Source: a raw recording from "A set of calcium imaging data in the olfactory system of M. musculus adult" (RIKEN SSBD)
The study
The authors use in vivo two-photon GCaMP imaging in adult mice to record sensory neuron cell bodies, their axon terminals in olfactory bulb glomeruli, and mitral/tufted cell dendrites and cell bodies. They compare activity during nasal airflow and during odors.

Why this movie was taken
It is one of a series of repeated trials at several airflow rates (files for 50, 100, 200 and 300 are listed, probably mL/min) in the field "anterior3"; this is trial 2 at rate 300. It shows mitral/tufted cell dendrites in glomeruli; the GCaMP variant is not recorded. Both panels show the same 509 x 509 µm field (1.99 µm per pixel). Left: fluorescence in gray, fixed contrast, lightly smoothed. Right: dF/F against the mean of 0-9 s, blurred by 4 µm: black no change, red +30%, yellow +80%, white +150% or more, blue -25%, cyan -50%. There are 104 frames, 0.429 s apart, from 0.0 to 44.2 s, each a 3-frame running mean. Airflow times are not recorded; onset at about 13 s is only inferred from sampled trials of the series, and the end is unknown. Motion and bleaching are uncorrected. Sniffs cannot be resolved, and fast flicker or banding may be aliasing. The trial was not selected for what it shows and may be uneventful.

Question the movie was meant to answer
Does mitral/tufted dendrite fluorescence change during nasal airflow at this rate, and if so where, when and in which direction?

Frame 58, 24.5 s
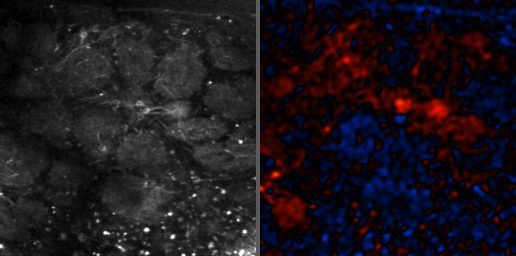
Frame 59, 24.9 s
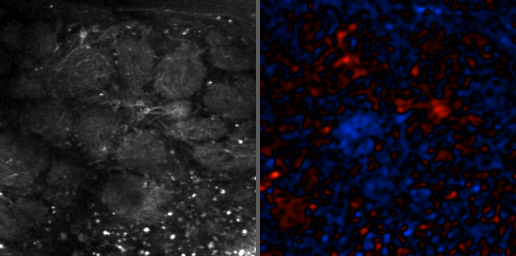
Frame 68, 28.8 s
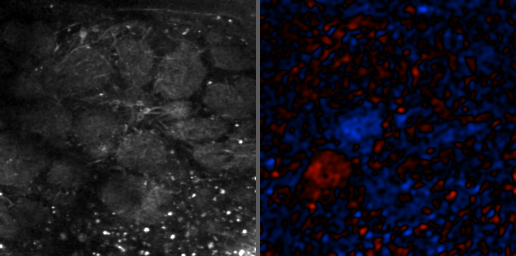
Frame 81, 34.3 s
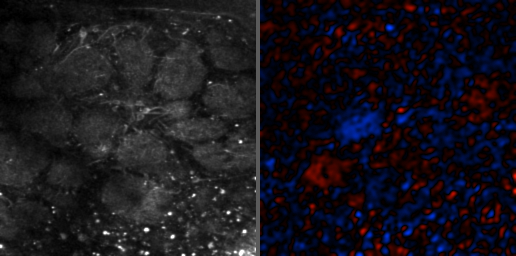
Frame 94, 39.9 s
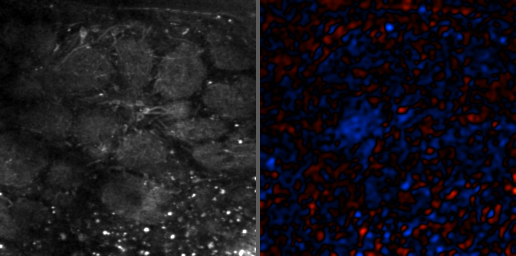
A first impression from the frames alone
One strongly responding tuft stays about 10% below its pre-airflow level for about 20 s after the shared response ends. Seen: after peaking near 140%, this tuft crosses baseline by 24.5 s, is about 10% below by 24.9 s, and is still about 9% below at 44.2 s, within its own outline. Equally strong neighbours settle near zero. Known: GCaMP decay should stop at baseline, and sensory terminals are under presynaptic inhibition. Inference: tonic or breathing-linked sensory release may be depressed after adaptation, or inhibition may outlast the stimulus by twice its duration. The notes record a smaller undershoot (about 6%) in repeat trials and a start about 7% brighter here, so part of the depth may be an elevated starting level wearing off.

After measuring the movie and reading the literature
One glomerulus stays dimmer after nasal airflow
After air is blown through a mouse's nose, one strongly activated glomerulus (a round input unit of the smell centre) stays dimmer than before for about 20 seconds in this trial, and less deeply in five other trials, possibly because its resting activity is turned down.

The decisive tests, a calcium-independent marker, sensory-terminal imaging, breathing traces and a no-airflow trial, cannot be run here. What is seen is a drop in fluorescence; its cause is untested.

Blowing air through the nose drives most glomeruli in this field up together, and when the signal collapses at about 24 s most return close to where they began. One central tuft falls through its starting level and stays low to the end of the recording. The depth is 17-19% in linearised display units, or about 9% if a plausible black level is restored, so the first reader's 10% stands. At 27-39 s it is lower than all 342 same-shaped patches elsewhere, and a sham split of the baseline shows nothing. A patch lower in the field also stays down by 8-9%, so the effect is strongest here rather than unique.

The dip appears in 6 of 6 movies at four airflow rates: it is clear in four (all three at 300, one at 100) and weak in 200_4 and 50_4. The main trial is the deepest and starts brightest.

A second sign points to ongoing activity. This tuft's slow fluctuations shrink in 6 of 6 trials, to a pooled half, below any other position. Taken trial by trial, the loss stands out from the field in four of six; in 300_1 and 200_4 it is ordinary, and the baseline is unusually restless in only three. I therefore infer, at about 60%, that airflow turns down the resting activity of this glomerulus. Slow recovery in the four 200-300 trials, and a higher level at the next-numbered trial's start, fit; slight recovery at 100 and further decline at 50 do not. Focus drift is real in the main trial and may add depth, but closely matched planes from different trials still differ in this tuft before and after airflow.

At rates 100 and 50 the tuft is already below baseline by 21 and 19 s, probably before airflow ends. Offset may not be needed, but airflow times are unrecorded and nearby patches fall further then.

The nearest paper opened, PMC13066794, reports long suppressed afterimages in mouse M/T glomeruli after odors. Resting activity that differs between glomeruli and depends on airflow is also known (PMC13116878), as is M/T suppression accompanied by lower glutamate (PMC8059884). What may be new is the airflow-alone case, in one glomerulus of one field. The probable source paper (Iwata et al. 2017) was not readable. Adaptation, GABA-B inhibition and bulbar inhibition cannot be separated. The running mean and the display cannot create the dip, only blur its timing and scale its depth.

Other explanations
1. FOCUS OR TISSUE SHIFT AS WHOLE CAUSE (about 10%). For: slow shift of 0.26-0.35 px and a larger fine-structure change in the main trial (correlation 0.952 v 0.976-0.979 in 300_1 and 300_3). Against: drop complete within about 1 s of the shared signal drop at 300; repeats in 5 of 5; best-matched planes still differ in this tuft: late 300_1 v baseline 300_2 (r=0.983) 0.121 v 0.146, late 300_2 v baseline 300_3 (r=0.973) 0.120 v 0.136. Focus adding to the main trial's extra depth is not excluded.

2. ELEVATED START WEARING OFF WITHOUT AIRFLOW (about 12%). For: the main trial starts 7-10% brighter than its repeats and is -3.4% at 9.5-12.4 s. Against: sham split of its baseline +0.3%; matched-length post-airflow minima lie below the pre-airflow minimum in 6 of 6. Start level probably does set part of the depth.

3. CALCIUM EXTRUSION, HYPERPOLARISATION, INDICATOR OR HAEMODYNAMIC EFFECT (about 15%). Against: two leading glomeruli with larger responses show only -2 to -3%; local annulus -4% to +3%. Cell-specific extrusion or hyperpolarisation remains possible.

4. BLEACHING (about 3%). Debris falls only 1-4%; the drop is abrupt, local and partly recovers.

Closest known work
NEAREST: PMC13066794 (passages opened). Mouse M/T glomerular GCaMP6f and locust recordings: after odors, ON-responding units are suppressed and others become active, for seconds and, with repeats, through the interval up to a minute. Same: M/T tufts, suppression after excitation, long persistence. Differs: odors, not airflow alone; population patterns. Left as new: only the airflow-alone case in one glomerulus, with a suggestion of reduced baseline fluctuation.
PMC13116878 (passages opened): resting activity differs between glomeruli and depends on sensory spiking and nasal airflow. Differs: ratiometric, nostril plugging and blockers; no post-airflow undershoot in passages seen.
PMC8059884 (passages opened): M/T suppression often accompanies glutamate below baseline. Differs: odor, during stimulus.
PMC4585128 (passages opened): 30 s odor reduces later evoked responses for minutes, attributed to sensory adaptation. Differs: evoked size, not resting level.
PMC3578271 (abstract only, not opened): offset responses in juxtaglomerular cells.

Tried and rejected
Random-ROI chance, sham split of the baseline, bleaching, lateral shift: rejected for the main trial. Focus-only account by comparing planes across trials: unlikely, not excluded for part of the depth. One-off in the main trial: rejected, though 200_4 and 50_4 are weak. Uniform fluctuation loss in all trials: my first summary was too strong; it is ordinary in 300_1 and 200_4. A tuft-specific onset before airflow ends at rates 100 and 50: the level is low then, but neighbouring patches are lower, so not specific. Shared common signal: baseline correlations with other tufts are mixed, inconclusive. A neighbour at x68,y170 rises +12 to +23% at 25.5-30 s in 6 of 6; link to this tuft untested.

Processing: the 3-frame running mean only blurs timing by about 0.4 s and lowers all SDs; thinned frames keep the effect. There is no projection or excerpting in time. Fixed display offset changes depth, not sign.

